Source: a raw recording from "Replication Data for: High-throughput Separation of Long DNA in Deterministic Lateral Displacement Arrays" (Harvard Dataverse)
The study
The authors drive purified, dye-stained DNA of different lengths by pressure through PDMS micropillar arrays (deterministic lateral displacement: each pillar row is slightly shifted, so objects may follow the flow or be pushed sideways). They test how DNA length, concentration and flow speed affect lateral position. There are no cells or enzymes.

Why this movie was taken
It is one of a pressure series recorded to compare outlet positions of long DNA at low and high concentration. Here phage T4 DNA (166 kbp) is at 23 µg/mL in 0.26x TE, with water plus Pluronic as running buffer; low salt swells the DNA, raising its concentration relative to overlap (C/C* about 8.8). Pressure is 1000 mbar, mean gap speed about 8.2 mm/s. Grey is widefield YOYO fluorescence of DNA; pillars are unstained (pitch about 18 µm, gaps 2.8 µm, row shift 1/50). Sample enters along one side, beside DNA-free buffer; which side is not stated. Flow is inferred to run bottom to top. 10x, 1.6 µm/pixel; 220 raw frames 101.7 ms apart (100 ms exposure), 35.51-57.79 s of a 93 s recording; flow start unknown. DNA travels roughly a field length per exposure, so individual molecules blur and apparent pattern motion may be aliased. Contrast is fixed, gamma 0.7.

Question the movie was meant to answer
Where across the array does the DNA leave at this pressure, and how does its distribution behave over time?

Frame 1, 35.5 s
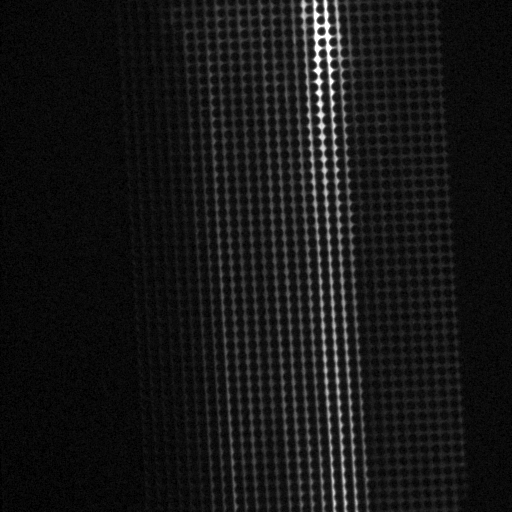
The system is a crowded polymer solution forced through an obstacle course. T4 DNA coils, stained with YOYO, squeeze between round pillars, the dark discs. Each successive row is slightly offset, so small objects zigzag with the streamlines, while those effectively larger than a critical size are bumped sideways along the pillar columns. DNA is soft, and the strong shear in the gaps probably stretches it, so its effective size depends on flow. At about nine times the overlap concentration, coils interpenetrate and can act collectively as a viscoelastic fluid. The movie tests where this DNA exits at high pressure, and whether its distribution is steady.

At this moment the DNA is already spread unevenly across the array. A few adjacent lanes, roughly two thirds of the way across, carry the most DNA. A dimmer, broad population fills many lanes on one side; on the other it drops sharply to a faint grid, either sparse DNA or background. The dense lanes brighten toward the outlet, where DNA fills the spaces around the pillars. Averaged over gaps and the wider pockets between rows, DNA should cross the field in a few tenths of a second, so this gradient probably reflects a concentrated packet or slowed DNA. One frame cannot distinguish these, or show whether the focused band reflects displacement or the inlet pattern.

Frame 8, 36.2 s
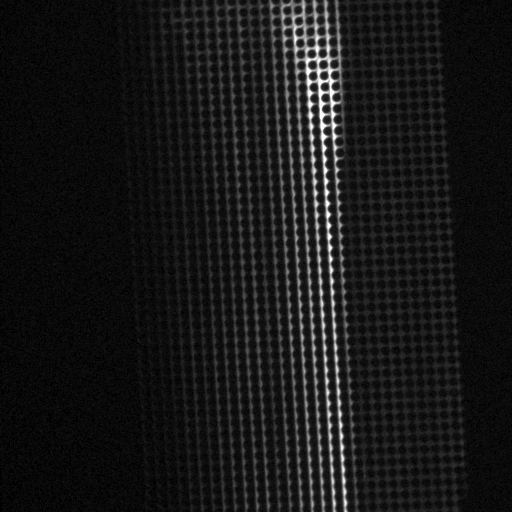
The DNA stream is not steady. It clears one dense zone near the outlet end and builds another within less than a second. The first accumulation faded over about 0.2 s to fairly even lanes. From 35.9 s, DNA began filling the spaces between rows as well as the lanes, forming an oblique patch that spans several lanes toward the DNA-rich side. The patch then brightened and extended upstream.

DNA moving with the stream should pass a stretch this short in one or two frames, so a patch that grows in place over several frames, and against the flow, probably marks DNA that is held back. That weakens my earlier idea of a single passing packet, though aliasing could still distort its motion. Entangled, stretched coils may build elastic stress that diverts flow across the columns; slow eddies between pillars would look similar.

The band's sharp edge also retreated by about one lane, leaving its outermost lane dim. Exit position therefore fluctuates, and simple size-based bumping alone would not predict that.

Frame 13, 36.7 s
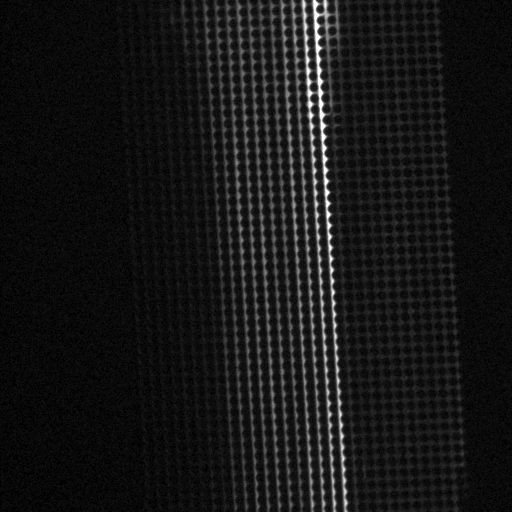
The DNA stream is releasing its accumulation and contracting into fewer lanes. The oblique spread across the columns goes first, by about 36.4 s. The DNA between rows then drains over the next 0.3 s, leaving mainly two dense lanes near the outlet. That release takes longer than DNA needs to pass through the patch, supporting DNA retention over a simple passing packet, though uneven supply from upstream could also contribute.

Meanwhile the broad population loses several of its outer lanes, while its remaining lanes brighten and become more even. Because this happens along the whole field, including its inlet end, the redistribution must partly originate upstream; the local patch cannot explain it alone. Elastic stress in the entangled coils may be repeatedly diverting and releasing flow there, but fluctuating sample entry would look similar.

The sharp edge retreats again, most clearly near the outlet, where a faint fringe of DNA around 36.4–36.5 s briefly lies beyond the main band. Both margins therefore fluctuate, making exit position time-dependent.

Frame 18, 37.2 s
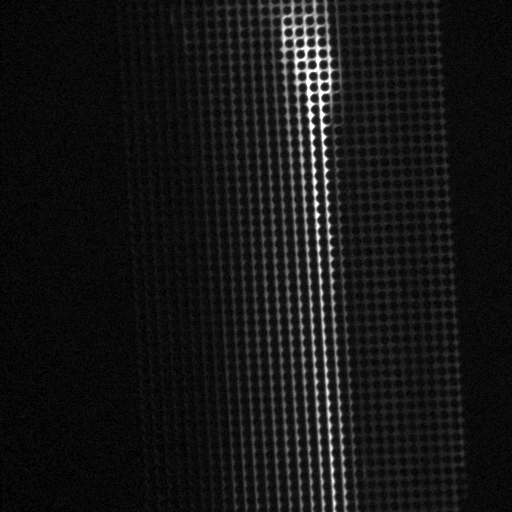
The DNA stream repeats its cycle, clearing the outlet end and then loading it again. By 36.8 s the DNA there is almost wholly confined to lanes, with one dense lane along the sharp edge. From 36.9 s it again fills the spaces between rows. By 37.0 s it forms an oblique patch, which brightens nearly in place into a compact block about four lanes wide. Lanes just beyond the block toward the outlet are dimmer, so the block looks like a local zone of slow or recirculating DNA rather than a uniform rise in supply.

The previous patch began about 1 s earlier in a similar place, suggesting repeated build-up and release of elastic stress by entangled coils. Two cycles do not establish a period, and aliasing could hide faster motion.

Along the whole field, the outer lanes of the broad population dim, the densest lane shifts one lane inward, and a faint lane appears beyond the sharp edge. Redistribution therefore again involves upstream flow or sample entry.

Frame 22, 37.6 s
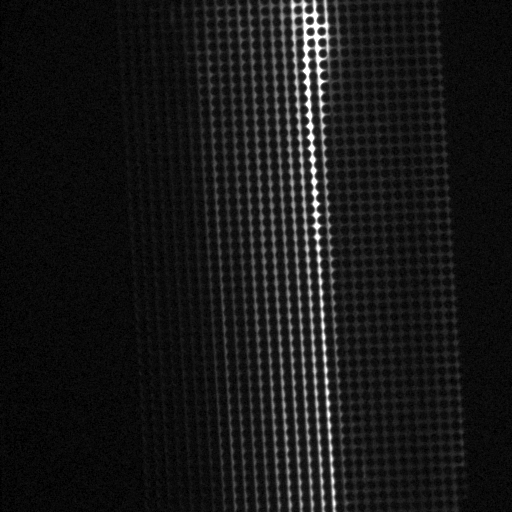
The DNA stream is unloading its side-to-side accumulation again, but this time retained DNA becomes concentrated along one lane. The block near the outlet shrinks from about four lanes to two or three and recedes toward the outlet over roughly 0.4 s. In one inner lane upstream of it, DNA swells into the pockets between successive pillars, and these beads become more prominent and reach further upstream by 37.6 s. The neighbouring lane on the sharp-edge side dims meanwhile.

Because the beads stay in place for several frames and spread upstream, against the flow, they probably mark slow or recirculating pockets where entangled coils linger, with tension along the lane perhaps keeping DNA from spreading sideways. A denser supply to that lane could look similar.

The faint lane beyond the sharp edge fades and the edge retreats about one lane, while the broad population brightens in its middle and outer lanes along the whole field, reversing the previous dimming. The supply from upstream is therefore probably being redistributed too, so local release is not the only cause.

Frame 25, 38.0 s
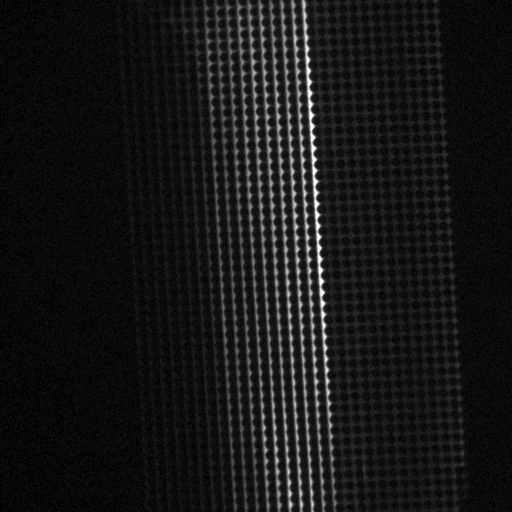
The DNA stream finishes unloading its second accumulation and settles into a single narrow, dense lane with a broad, fairly even population beside it. The block near the outlet shrinks at 37.7 s and is gone by 37.8 s. The lane just beyond the dense one fades with it, so the sharp edge retreats by about two lanes at the outlet but only about one at mid-field.

The beads in the dense lane thin more slowly. By 38.0 s this DNA forms a nearly straight thread with pocket filling mainly on its sharp-edge side, consistent with less DNA being held between pillars, though I cannot separate drainage from reduced supply.

At the inlet end, the edge lane dims while lanes two to five inward brighten, and the middle and outer lanes brighten along the field. DNA arriving from upstream is therefore already shifted sideways, probably by elastic instability or uneven sample entry. Two build-and-clear cycles, roughly 1 s apart, now support recurrence without proving periodicity.

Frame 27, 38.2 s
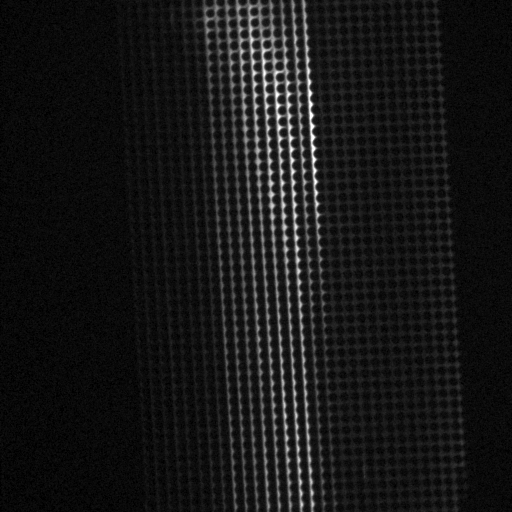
The DNA stream begins a third build-up as its dense edge lane empties, so the "settling" I described at 38.0 s was only a brief pause. At 38.1 s DNA starts filling the pockets of several inner lanes near the outlet. By 38.2 s it bridges between lanes around the pillars, forming an oblique patch that reaches back toward the sharp edge at mid-field. Onsets near 35.9, 36.9 and 38.1 s strengthen the case for a recurring cycle of roughly 1 s, probably entangled coils loading and releasing elastic stress.

The edge lane meanwhile loses DNA from the inlet side first. Its dense part shortens toward the outlet by about 16–20 rows in 0.2 s, roughly 1.5 mm/s or one fifth of the gap speed, so DNA held in pockets is probably draining, unless aliasing misleads. At the inlet end the densest lanes already lie two or three inward from the edge, so supply has shifted too, and upstream instability or uneven entry could seed the patch.

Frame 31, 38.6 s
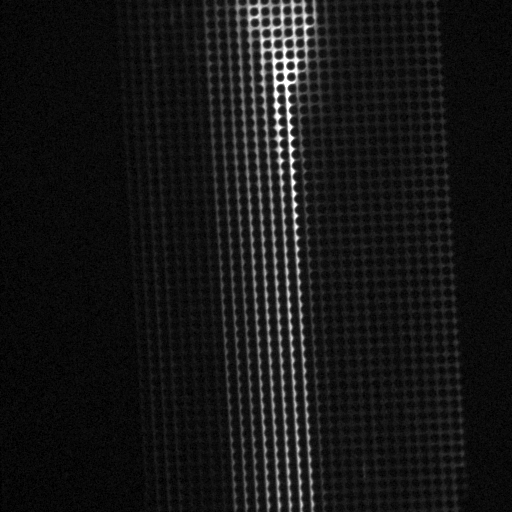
The DNA stream carries its third build-up through to a compact, wedge-shaped accumulation, while the old edge lane empties. By 38.3 s that lane is largely drained, leaving DNA only near the outlet, and a lane about two inward becomes the new sharp edge. The oblique patch then leaves the inner lanes and gathers toward this edge. By 38.6 s DNA surrounds the pillars across five or six lanes at the outlet, narrowing upstream to two bright lanes with beaded pockets.

At 38.4–38.5 s, DNA bridges sharply around individual pillars into lanes beyond the new edge, so some is probably crossing columns there, against the pattern of simple bumping. Stress in entangled, stretched coils could slow flow and divert it sideways; recirculation remains possible.

At the inlet end, the main lanes change little apart from fading fringe lanes. That favours local retention for this growth, although the earlier shift in supply may have seeded it.

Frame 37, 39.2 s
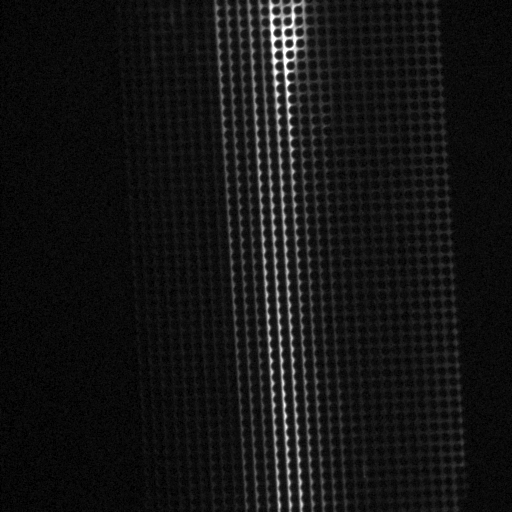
The DNA stream slowly unloads its third accumulation while a new redistribution arrives from upstream. From 38.6 to 39.1 s the wedge narrows from five or six lanes to about two or three, and the beaded pockets upstream of it thin. Some DNA still surrounds pillars at the outlet at 39.2 s. This clearance lasts longer than DNA should need to cross the whole field, so entangled DNA is probably draining from slow or recirculating zones. No fresh oblique patch has formed about 1 s after the last onset, which weakens the case for a regular cycle.

From about 39.0 s, faint DNA lanes appear beyond the sharp edge at the inlet end and extend to near the remaining accumulation by 39.2 s. The former edge lane dims from the inlet side, the densest lanes lie one or two inward, and the broad population loses its outermost lane. DNA is therefore entering already redistributed, so the softened edge is not simply spillover from the outlet block. Upstream elastic instability or uneven sample entry could cause this.

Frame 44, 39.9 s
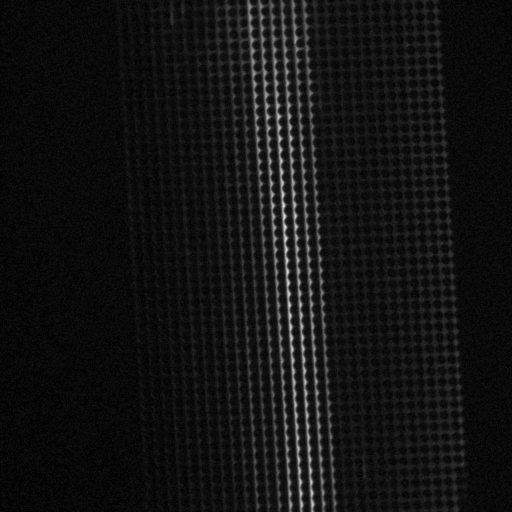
The DNA stream finishes clearing its third accumulation and relaxes into a band of about five or six more evenly loaded lanes. The outlet block shrinks through 39.4 s, is a faint remnant by 39.6–39.7 s, and is gone by 39.8 s. DNA bridging around pillars beyond the dense lanes recedes toward the outlet over the same time, consistent with entangled coils draining from slow pockets as elastic stress falls.

The whole band also moves one or two lanes toward the sharp-edge side. Lanes that were a faint fringe at the inlet end become well loaded and end abruptly, while the broad population's outer lanes fade and its margin softens. Because this spans the field, redistributed supply probably contributes to the clearance, whether from upstream instability or uneven entry.

From about 39.6 s, faint DNA fills pockets near the outlet on the broad side, possibly a weak new diversion. With no dense block nearly 2 s after the last onset, the roughly 1 s cycle has at least stretched or skipped a beat, perhaps because this larger block took longer to clear.

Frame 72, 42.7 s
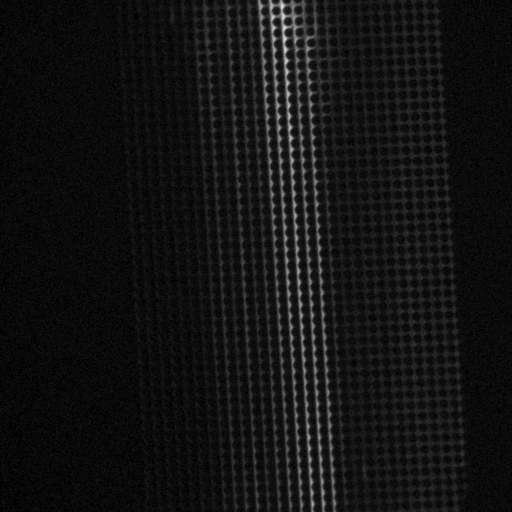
The DNA stream goes through another strong build-up and release, then two weaker ones, and resumes a beat of about 1 s. By 40.4 s DNA surrounds the pillars across about four lanes at the outlet, with beaded pockets trailing upstream; the faint diversion seen at 39.6–39.9 s may have been its precursor. By 40.8 s most retained DNA lies in one beaded lane, and by 41.1–41.3 s it has cleared into several evenly loaded lanes. This repeats the earlier collapse onto a single lane, consistent with entangled coils draining last from slow pockets. Smaller accumulations peak near 41.6 and 42.5 s, with clear lanes between them, and DNA bridges toward or past the sharp edge. Pocket filling thus peaks at 40.5, 41.6 and 42.5 s, so the loading cycle keeps its timing although its strength falls.

The broad population also changes: its outermost lanes fade along the field, and by 42.2 s dim lanes partly separate an outer pair from the main band. Such field-long, lane-by-lane partitioning probably arises upstream, through elastic instability or uneven entry, and not from outlet retention alone.

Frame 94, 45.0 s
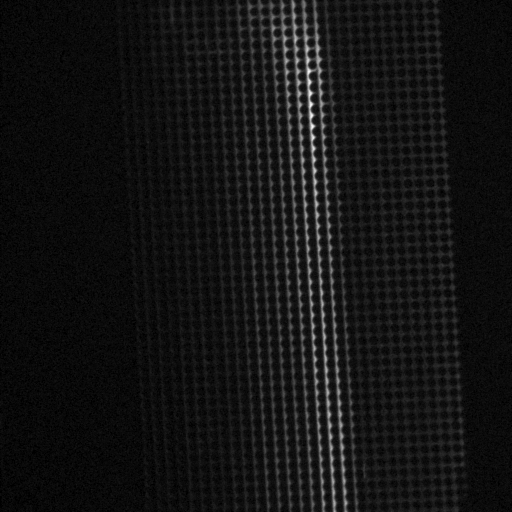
The DNA stream sheds its accumulation, then goes through two smaller, narrower ones while the whole band drifts toward the sharp-edge side. By 43.1 s the outlet end has cleared. At 43.4–43.5 s DNA again bridges around pillars there, spilling past the edge, and by 43.9 s this too is gone. Another small block, mostly one or two lanes wide with beads trailing upstream, stands at 44.4 s and has cleared by 44.7 s. Peaks about 0.9–1.0 s apart keep the beat of the previous seconds. Entangled, stretched coils probably linger in slow or recirculating pockets each time. At 45.0 s beads return along the dense lane toward mid-field, and DNA fills pockets across several inner lanes near the outlet, an oblique spread resembling those that preceded earlier blocks, so a new diversion may be starting.

The edge gains one to two lanes over the interval, while the outer pair of broad-population lanes fades and the remaining ones grade more smoothly. The shift already exists at the inlet end, so upstream instability or uneven entry probably drives it, with local retention superimposed. Exit position is still wandering, with no sign of settling.

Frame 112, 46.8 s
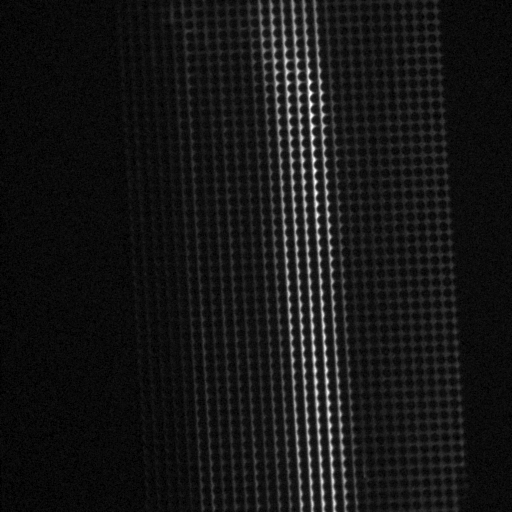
The DNA stream completes another build-up and release, then reorganises from a graded band into two distinct tiers. The oblique spread at 45.0 s did precede a block: by 45.3 s DNA is packed around pillars across two or three lanes at the outlet, with faint bridges past the sharp edge. By 45.6 s it has collapsed mainly onto one beaded lane, and by 45.9 s most has cleared. This again fits entangled coils draining last from slow pockets along one column.

From 45.9 s the DNA loads about five lanes more evenly, and by 46.8 s these stand out abruptly from a dim broad population, which has its own fairly clear outer margin. Because the step already exists at the inlet end and runs the whole field, it probably arises upstream, through elastic instability or uneven entry. Moderate pocket filling and small bridges near the edge persist at 46.2–46.8 s, but no comparable block appears in the frames sampled.

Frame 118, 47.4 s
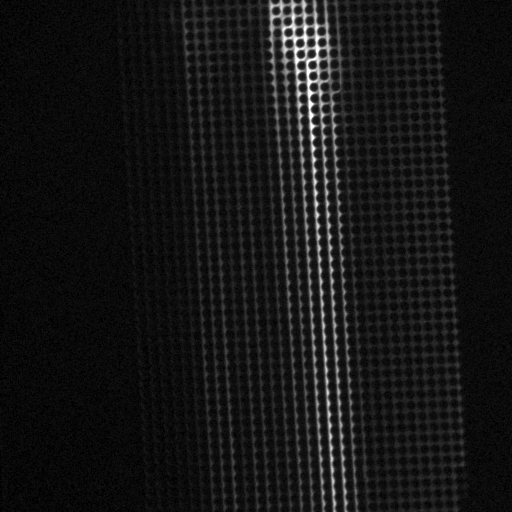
The DNA stream loads another strong accumulation, and this one starts at the sharp edge. Until 47.0 s the dense tier is nearly steady. At 47.1 s DNA bridges around pillars in the edge-side lanes a few rows short of the outlet end, and by 47.2 s an oblique patch runs from there into the inner lanes nearer the outlet. By 47.4 s DNA surrounds pillars across four or five lanes, trailing upstream into one beaded lane, with bridges hooking into lanes past the former edge. The 0.3 s growth again favours entangled, stretched coils slowing and diverting flow over a moving packet.

From 47.1 s the whole band also shifts toward the sharp-edge side: at the inlet end the inner dense lanes dim, an edge lane brightens, and the broad population's outermost lane fades. This coincidence suggests redistributed supply, from upstream instability or uneven entry, may trigger the local block, though one-frame timing cannot establish cause.

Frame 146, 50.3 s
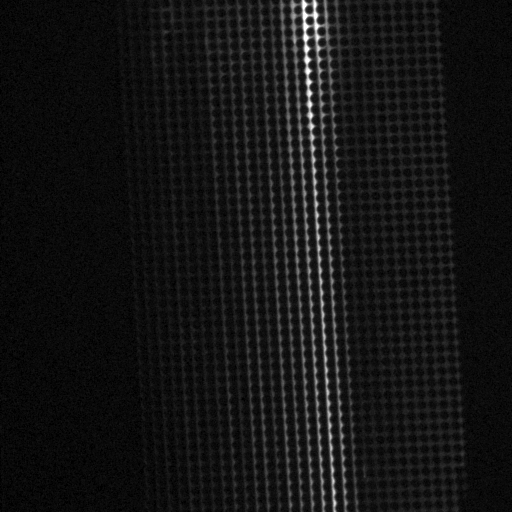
The DNA stream clears the 47.4 s block, then goes through one weaker and one strong build-up, each ending in collapse towards a single lane. By 47.9 s only two or three dense lanes remain. At 48.3 s DNA bridges around pillars obliquely, from the sharp edge just short of the outlet into inner lanes; at 48.5 s this has become a small block about three lanes wide, hooking past the edge, and by 48.8 s DNA is mostly in one dense lane. Pocket filling across inner lanes at 49.3 s precedes a new block, about four lanes wide at 49.8 s. By 50.3 s this has shrunk to a long beaded lane with a second beside it at the outlet, again fitting entangled coils draining last from slow pockets. Successive blocks stand about 1.1–1.3 s apart.

Supply changes too: at 49.3 s the inlet end is loaded most heavily at the edge, but by 50.3 s one lane inward. The broad population loses its distinct outer pair and grades smoothly. Upstream instability or uneven entry probably contributes, and exit position remains unsettled.

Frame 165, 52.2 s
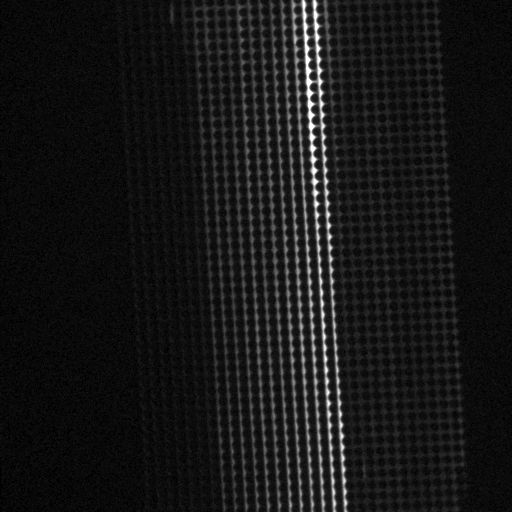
The DNA stream runs through two more build-ups, then contracts abruptly into a band with sharp margins on both sides. At 50.6 s the dense lane breaks up short of the outlet, where DNA spreads obliquely into inner lanes. A block several lanes wide stands there at 50.8–50.9 s and has shrunk mostly to lanes by 51.2 s. A stronger one, with bridges hooking past the sharp edge, appears by 51.6 s. It still surrounds pillars at 51.9 s and narrows to two lanes by 52.1 s, and the inner one's swollen pockets persist further upstream at 52.2 s, again suggesting that entangled coils drain last along one column.

Between 51.9 and 52.2 s, the broad population brightens and evens out, while its faint outer lanes nearly empty and the fringe past the sharp edge fades. Both changes span the field, inlet end included, so redistribution probably arises upstream, through elastic instability or uneven entry. The smooth grading at 50.3 s was therefore also temporary.

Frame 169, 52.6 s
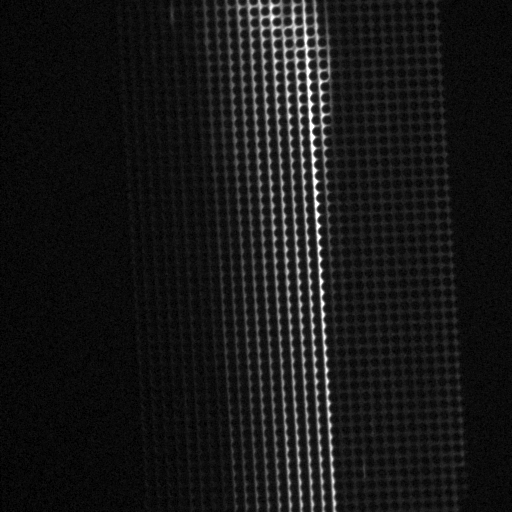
The DNA stream goes straight from unloading into another build-up, as its supply shifts away from the sharp edge. The two dense outlet lanes thin first, by 52.3 s, leaving the inner one beaded. At 52.4 s the edge lane dims at the inlet end while DNA faintly fills pockets across inner lanes at the outlet. By 52.5 s this is an oblique patch. By 52.6 s it surrounds pillars across about six lanes, with bridges hooking around pillars just past the edge.

The edge lane meanwhile empties from the inlet side over about 0.2 s, persisting only near the outlet. This slow emptying again fits entangled coils held in slow or recirculating pockets.

The broad population's outer lanes fade and the middle ones brighten along the field, so the band narrows from both sides. Upstream instability or uneven entry may trigger the block, but at 47.1 s the supply moved the opposite way, so a particular direction of shift does not seem to be required.

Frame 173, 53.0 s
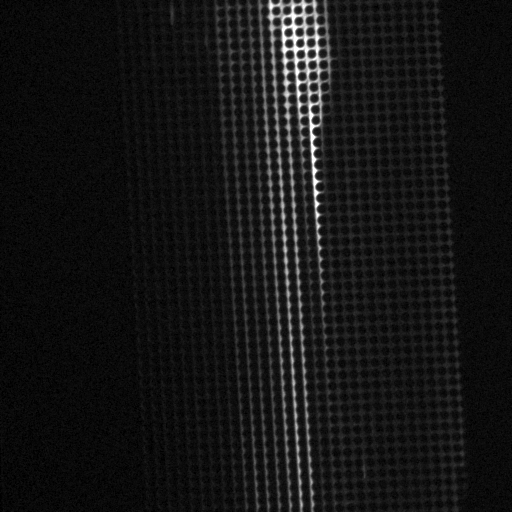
The DNA stream concentrates its build-up into a compact block while its supply contracts inward. The oblique spread leaves the inner lanes by 52.8 s. By 53.0 s DNA packs around pillars across about four lanes near the outlet, and the block extends further upstream, with a faint fringe beyond its edge.

From 52.8 s DNA thins at the inlet end in the lane just inside the sharp edge, then in the edge lane. By 53.0 s the densest inlet lanes lie about two further inward and the broad population is dimmer. The total pocket filling at the outlet holds near its maximum from 52.7 to 53.0 s while edge-side supply falls at the inlet. The loss needs a few tenths of a second to travel through the field, however, so the block may still be fed by DNA that entered earlier, and this alone does not prove local retention.

The edge lane outlasts its inner neighbour and its beaded remnant empties from the inlet side, over some twenty rows in about 0.2 s. At roughly 1.6 mm/s this is well below the gap speed, so entangled coils are probably draining from slow pockets, aliasing permitting. Upstream instability or uneven entry probably still causes the shift itself.

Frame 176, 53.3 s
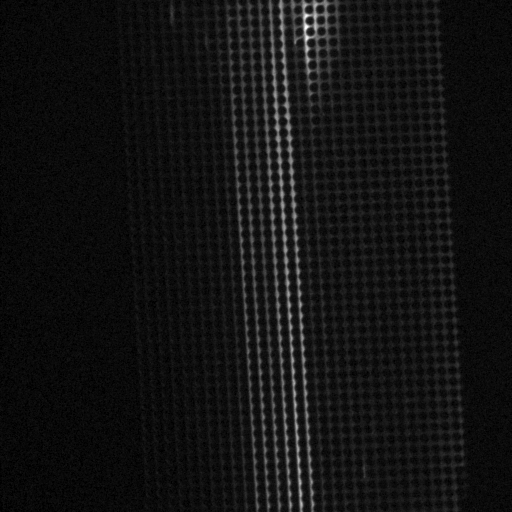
The DNA stream unloads its block after the edge lane that fed it runs dry, leaving the remnant stranded outside the main band. The beaded tail empties from the inlet side, retreating roughly five to six rows per 0.1 s, or about 1 mm/s, slower than the nine or ten rows it lost per 0.1 s further upstream. The block shrinks with it: DNA bridges stepwise around pillars past the edge at 53.1 s, and by 53.3 s only one short lane with faint pocket filling remains at the outlet, separated from the band by dim lanes. Entangled coils are probably draining from slow pockets with little resupply, and most slowly near the outlet, where the pockets are fullest.

Meanwhile about six lanes carry the DNA along the field, most heavily in the two nearest the new edge, with a sharp margin on both sides. Upstream instability or uneven entry thus probably still sets where DNA travels.

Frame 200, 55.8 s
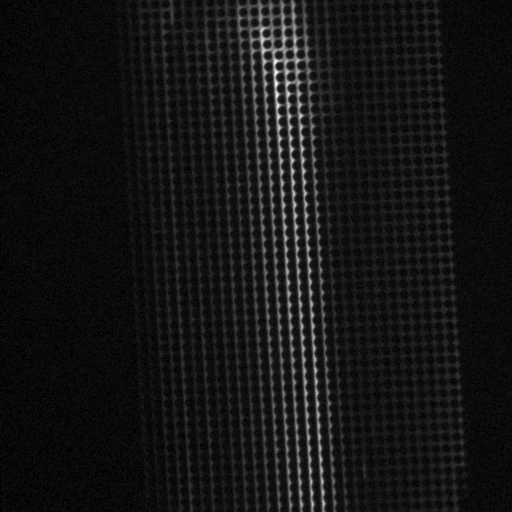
The DNA stream goes through another strong build-up and collapse, begins a further one, and regains the broad population it had largely lost. The stranded remnant is gone by 53.7 s, when DNA instead fills pockets across the main band at the outlet. This mostly subsides by 54.1 s, but by 54.5 s DNA again packs around pillars. At 54.9 s it forms a dense block feeding from one long beaded lane, with stepwise bridges into dimmer edge-side lanes. Most has cleared by 55.3 s, and by 55.8 s a new oblique patch spans about five lanes. This again fits entangled coils slowing, diverting flow and draining last along one column.

Along the whole field, the sharp edge moves out about two lanes, first as a faint fringe, while DNA reappears in many broad-side lanes. The sharply bounded band at 53.3 s was therefore temporary. Upstream instability or uneven entry probably drives this wandering, so exit position still has not settled.

